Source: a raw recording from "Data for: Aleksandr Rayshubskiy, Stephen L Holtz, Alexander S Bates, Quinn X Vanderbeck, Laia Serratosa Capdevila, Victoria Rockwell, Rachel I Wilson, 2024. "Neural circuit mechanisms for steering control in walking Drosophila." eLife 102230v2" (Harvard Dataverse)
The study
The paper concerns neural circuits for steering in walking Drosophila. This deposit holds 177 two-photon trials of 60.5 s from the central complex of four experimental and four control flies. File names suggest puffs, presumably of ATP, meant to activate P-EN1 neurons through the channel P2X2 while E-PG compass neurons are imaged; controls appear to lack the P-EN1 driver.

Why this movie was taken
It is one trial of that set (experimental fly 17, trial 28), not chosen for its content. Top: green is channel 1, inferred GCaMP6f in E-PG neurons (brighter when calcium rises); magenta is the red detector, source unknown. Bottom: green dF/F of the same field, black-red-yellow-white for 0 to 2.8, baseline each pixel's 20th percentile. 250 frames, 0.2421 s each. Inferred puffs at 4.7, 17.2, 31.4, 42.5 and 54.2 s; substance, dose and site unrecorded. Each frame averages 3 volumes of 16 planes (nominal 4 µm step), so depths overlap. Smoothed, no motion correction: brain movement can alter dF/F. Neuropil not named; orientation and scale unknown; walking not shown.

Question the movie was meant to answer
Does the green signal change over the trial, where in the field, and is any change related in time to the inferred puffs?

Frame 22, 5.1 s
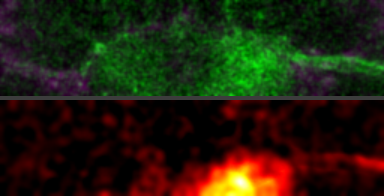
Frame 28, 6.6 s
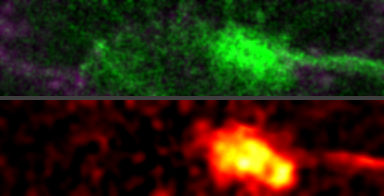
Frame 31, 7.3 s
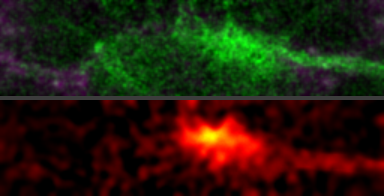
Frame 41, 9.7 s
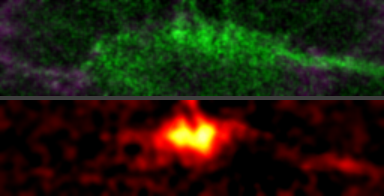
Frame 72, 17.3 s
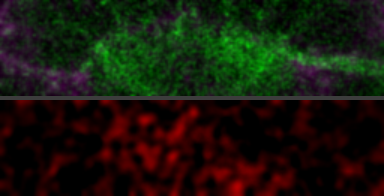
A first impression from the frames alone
Five puffs call the E-PG bump to one fixed site, whatever its earlier position. Seen: strong activity centred on nearly the same deep wedges after all five inferred puffs (for example 5.1, 17.5, 32.1, 43.0 and 54.9 s). The last visible bump was near the midline before four puffs and in the lobe before the fourth. At 17.5 s the bump appears without crossing the wedges between. Known: P-EN cells project to the ellipsoid body with an offset, so local P-EN drive should favour one site, whereas a velocity-like signal should push the bump from wherever it is. Inference: strong local drive overrides the ring like a position command. Weaknesses: only the fourth puff had a clearly different start, that bump had already faded, puff times are inferred, and the field's edge cuts off the true centre.

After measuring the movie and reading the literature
Puffs light the compass at one spot
After each of five puffs meant to activate helper neurons, this fly's compass activity appeared at the same place, which the source paper's Methods already say tends to happen, but whether the puff overrides an existing bump is not settled here.

Two tests come first because they limit the claim. Whether the puff overrides an existing heading bump needs a live bump at the moment of the puff; only 7 of 16 puffs have a clear one, and just 1 of 5 in this movie. In the clearest cases it was already falling beforehand: in fly 23 from 0.86 to 0.27 and from 1.45 to 0.52. Fly behaviour, dose and pipette position could not be tested.

What is seen is a fixed landing place. A fly's heading is carried by a bump of activity in E-PG neurons around the ellipsoid body. After 5 of 5 puffs here, activity appears at the same deep right wedges, x239-245, y74-79. Post-puff maps correlate 0.98 against a shifted-puff median of 0.16. The same holds for 6 of 6 puffs in fly 22 and 5 of 5 in fly 23, each fly with its own site. In one control, 0 of 10 puffs evoke a clear new bump; of its four puffs with a clear bump, three moved at most 20 degrees and one moved 60.

Fly 23 argues best against a fixed push. One clear left start shifts +60 degrees and two clear right starts shift -140 and -160, all to one sector (frames). That is three events. In fly 22 at 47.6 s, the existing bump kept rising and its old site was still active 0.7 s later.

Projection and cropping matter. Sixteen overlapping planes are averaged, and 16-39% of the half-maximum area touches the lowest six rows in experimental movies, so true centres are unknown and spread may be hidden. Correlations stay at 0.81-0.97 without the lowest 20 rows, and motion in the main movie is at most 0.6 px, so processing is unlikely to create the effect. At 0.24 s per frame a jump cannot be told from a quick sweep.

The simplest account is that a stationary pipette drives much the same P-EN1 cells each time, which excite the same E-PG wedges. The cells and any suppression of the old bump are inferred.

The nearest paper I opened is the source, PMC12279373. Its Methods say 'the bump tended to jump to the same location in every trial' and that puffs were hand-timed for large jumps, so starts are selected. The Results call the stimulus a fictive turn. PMC9286743 describes earlier bump jumps to stimulated heading cells. What remains is quantification only. Verdict: fixed landing confirmed and already stated in the source; override not established.

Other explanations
(1) Fixed push from wherever the bump is: over clear starts in fly 23 (3 of 5 puffs), one left start shifts +60 and two right starts shift -140 and -160 deg to the same sector; landing concentration 1.00, shift concentration 0.40. Fly 22 clear starts (3 of 6): 0.99 and 0.58. Against, but only 6 events outside fly 17, with selected starts; about 5%. (2) Evoked activity simply appears at a driven site after the old bump has independently faded: NOT excluded, and fits several events; it keeps the fixed site but drops the 'override'; about 45%. (3) Same start every time makes landing look fixed: possible for fly 17 alone, not for fly 23; about 3%. (4) Brain motion, field edge or depth averaging makes places look alike: shift <=0.6 px (main movie only), correlations survive removal of the edge rows, control shows no such site; cannot create the effect but can hide spread; <3%. (5) ATP acting on E-PG cells or leaky P2X2: 0 of 10 control puffs, and Fig. 4B as described; <3%. (6) Startle turn to one heading: walking not shown, so untested; about 3%. (2) overlaps the best explanation, so these do not sum to 100.

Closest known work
Nearest opened: PMC12279373, the same data and the same statement; left as new is only a landing-versus-start measurement and the check that old bumps often fade first. PMC9286743 (opened) describes Kim et al. 2017: local optogenetic stimulation makes the bump jump to the stimulated place; same idea, but heading cells are driven directly rather than P-EN. PMC5440168 (opened): P-EN activation excites E-PGs ex vivo and P-EN projections are offset; no relocation. PMC10881397 (opened): ATP/P2X2 in the bridge, but on PFL2. PMC10881393 (opened): focal FC2 stimulation sets goal angles. Green et al. 2019: not found, not opened; known only as cited in PMC12279373.

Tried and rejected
Whole-field brightening as a puff marker fails in fly 23 (change +0.020 and -0.125). My first wording, that fly23 t02 starts in the left lobe before all its puffs, was too wide: only 1 of 3 is clear (8.7 sd; the others 1.9 and 1.4 sd). My first wording that the control bump stays put was also too wide: 4 of 10 control puffs have a clear bump, 3 of 4 moved <=20 deg, one moved 60 deg. The bump about 1 s before both fly23 t05 puffs may reflect hand timing, unproven. Not run: behaviour, slope over 177 trials, pipette move or dose change, further controls (all five other-movie openings used).

